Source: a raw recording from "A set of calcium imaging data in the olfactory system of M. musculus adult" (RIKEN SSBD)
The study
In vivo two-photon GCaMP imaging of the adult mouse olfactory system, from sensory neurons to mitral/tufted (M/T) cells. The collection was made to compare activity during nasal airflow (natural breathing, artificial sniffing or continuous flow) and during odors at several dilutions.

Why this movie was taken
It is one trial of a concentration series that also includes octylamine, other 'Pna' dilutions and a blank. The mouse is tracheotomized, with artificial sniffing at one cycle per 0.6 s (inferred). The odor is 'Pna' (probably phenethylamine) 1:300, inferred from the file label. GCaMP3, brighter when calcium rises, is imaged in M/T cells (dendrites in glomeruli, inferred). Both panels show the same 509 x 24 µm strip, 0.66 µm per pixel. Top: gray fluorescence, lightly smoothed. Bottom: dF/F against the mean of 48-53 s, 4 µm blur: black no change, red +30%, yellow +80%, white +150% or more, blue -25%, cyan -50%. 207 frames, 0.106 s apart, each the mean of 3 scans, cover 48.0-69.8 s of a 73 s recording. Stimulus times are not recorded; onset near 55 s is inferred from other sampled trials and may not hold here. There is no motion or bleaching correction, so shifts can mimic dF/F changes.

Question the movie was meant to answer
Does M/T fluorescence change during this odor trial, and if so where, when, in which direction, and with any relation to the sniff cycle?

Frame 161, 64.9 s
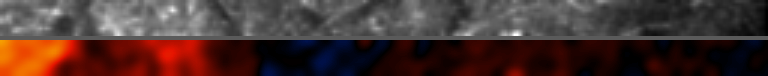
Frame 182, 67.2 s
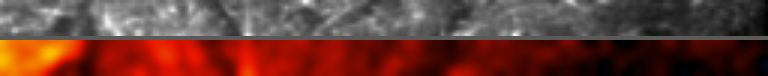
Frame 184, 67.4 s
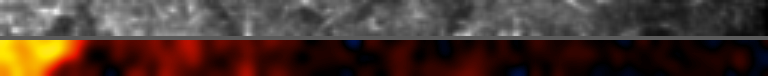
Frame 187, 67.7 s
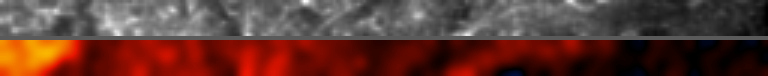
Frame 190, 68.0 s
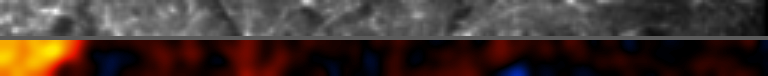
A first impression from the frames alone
One glomerulus slips to about 0.2 s behind its neighbours in the shared sniff cycle after odor. Seen: the late glomerulus is in step with the patch before odor. From about 65-66 s its peaks (66.7, 67.4, 67.9, 69.2 s) follow the neighbours' by 0.1-0.2 s. At 67.4 and 68.0 s it is near maximum while the rest of the strip is near a trough. My notes record that it stays in step in the blank. Known: inhalation-linked input timing differs between glomeruli and odors. Inference: low-level amine drive reaches threshold later in the sniff than airflow drive, so one glomerulus may switch from an airflow phase to an odor phase, and a residual odor could be encoded as phase. The lag is only one to two frames, and slower calcium decay on a high signal could add to it.

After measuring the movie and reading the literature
One glomerulus lags the sniff rhythm after odor
In one trial in one mouse, a glomerulus that pulsed in step with its neighbours before an amine odor brightened about 0.2 s (a third of a sniff cycle) later than them afterwards, in 8 of 8 sniffs, but the cause is untested and odor-related shifts in sniff timing are already known.

What cannot be tested comes first: there is no odor or pump trace, raw scan, sensory-axon recording or calcium-insensitive control, so this report establishes a timing change in fluorescence and not its cause.

Before odor the strip of M/T neuropil pulses together with the artificial sniff. After odor the glomerulus at the left edge falls behind. At 64.8-69.2 s, 8 of 8 sniffs lag the patch by more than 43 ms and 7 of 8 by more than 100 ms, with the same counts against the middle neuropil; 0 of 12 did so before odor and 1 of 33 in the blank passed 100 ms. The mean lag is 201±22 ms at 65-69.8 s. It survives detrending and noise injection, fills the visible glomerulus and stops at its border. Averaging three scans lowers precision but affects all regions alike. The lag is larger than first stated and starts earlier, at about 60 ms during the response, with a ragged stretch at 62.5-65 s.

Repetition is limited. In Pna 1:8100, 4 of 5 sniffs at 62.5-65 s lag by more than 100 ms, but the rhythm barely exceeds neighbouring frequencies. Pna 1:900 is mixed and at noise. In octylamine the glomerulus lags the patch in 12 of 13 post-odor sniffs, yet never by 100 ms behind the middle neuropil, which shifts as well. 'One glomerulus behind all neighbours' is thus clear in 1 of 4 odor trials, suggestive in 1 more.

Slow calcium decay is the ordinary alternative. Linear bounds and a crude nonlinear simulation give only tens of milliseconds, and lags differ at similar brightness (17-72 against 127-210 ms). Against me, lag rises with brightness across usable windows (rho 0.70, n=19), and the late rhythm's best frequency is 1.62 Hz, though its range includes the sniff rate. I favour a true change in drive or inhibition at about 60%. Later threshold crossing, inhibition and clearance of residual amine remain untested, as does any coding role.

The nearest opened paper, PMC7378796, reports odor-evoked sniff-phase advances in putative mitral cells; PMC6597857 describes varied inhalation timing and clean-air suppression. The probable source, Iwata et al. 2017, concerns phase coding of odor identity by title but was not opened. What is left is a growing post-odor lag in one glomerulus of one mouse: a new case of a known kind.

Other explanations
Rivals 1 and 2 are mechanisms within the best reading; 3-6 are alternatives to it.
1. Sniff-locked inhibition of a tonically raised glomerulus (about 30%). For: lag nears antiphase (244 of 600 ms); PMC6597857 finds inhalation-linked suppression that depends on baseline activity. Against: inhibition not measured.
2. Residual amine cleared by each clean-air inhalation (about 10%). For: Pna8100 goes from 7 ms during odor to 156 ms at 62.5-65 s; the late signal outlasts odor longer in Pna300 than in weaker Pna. Against: octylamine already lags about 138 ms during odor; odor not recorded; weak post-odor signal in two trials.
3. Level-dependent calcium or indicator kinetics (about 20% as main cause). For: lag-brightness correlation. Against: single-pole bounds, nonlinear simulation, and different lags at similar brightness. The simulation used guessed constants.
4. An independent or drifting rhythm near the sniff rate (about 10%). For: best frequency 1.62 Hz, single-sniff lag climbing from 48 to 267 ms. Against: interval includes the sniff rate; 4 sniffs plateau at 189-220 ms.
5. Slow fluctuation read as phase (<3% in the main movie; not excluded in post-odor Pna900 or Pna8100).
6. Motion, bleed, averaging or display (<5%). Averaging 3 scans and smoothing act equally on all regions, so they cut amplitude and timing precision but cannot delay one glomerulus; the strip excerpt leaves the glomerulus cut by its edge. Shifts <=0.1 px and no lag in the blank argue against motion.

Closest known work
Nearest opened: PMC7378796. Same: odor shifts sniff phase in M/T cells, with putative mitral cells going from 268.6 to 206.7 ms after inhalation. Differs: an advance, in spikes, during odor; putative tufted cells do not shift. Left as new: a lag of a whole glomerular calcium signal, still growing after the inferred odor end, in 1 trial.
PMC6597857 (opened). Same: varied M/T inhalation timing, clean-air suppression, nasal odor clearance as a suggested cause. Differs: 0.25 Hz inhalation, GCaMP6f, no phase migration in passages read.
PMC12506969 (opened in part): airflow sensing in the bulb; cites phase coding. Differs: interneurons and behaviour.
PMC13066794 (opened in part): persistent post-odor activity; text search found no sniff-phase analysis.
PMC3610170 (opened in part): M/T calcium predicted from sniff timing; no glomerulus-specific phase change in passages read.
PMC8059884 (abstract only): variable latency of inhalation-linked glutamate onto M/T dendrites.
Iwata et al. 2017: not opened; probable source.

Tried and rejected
Rejected as main cause: motion, saturation and repeated frames, bleed from neighbours, detrending and slow fluctuation, linear decay differences. Not fully rejected: level-dependent kinetics, given the lag-brightness correlation, and a rhythm of slightly different frequency. My first count of 2 of 3 repeating movies was too wide: measured against the middle neuropil, octylamine shows no late-specific lag after odor (0 of 13 sniffs >100 ms). Subtracting the pre-odor vector gave near-antiphase components even with the signal back at baseline (Pna900, Pna8100), so it was not used. Irregular half-sniff fluctuation, present in the blank too, was not pursued.

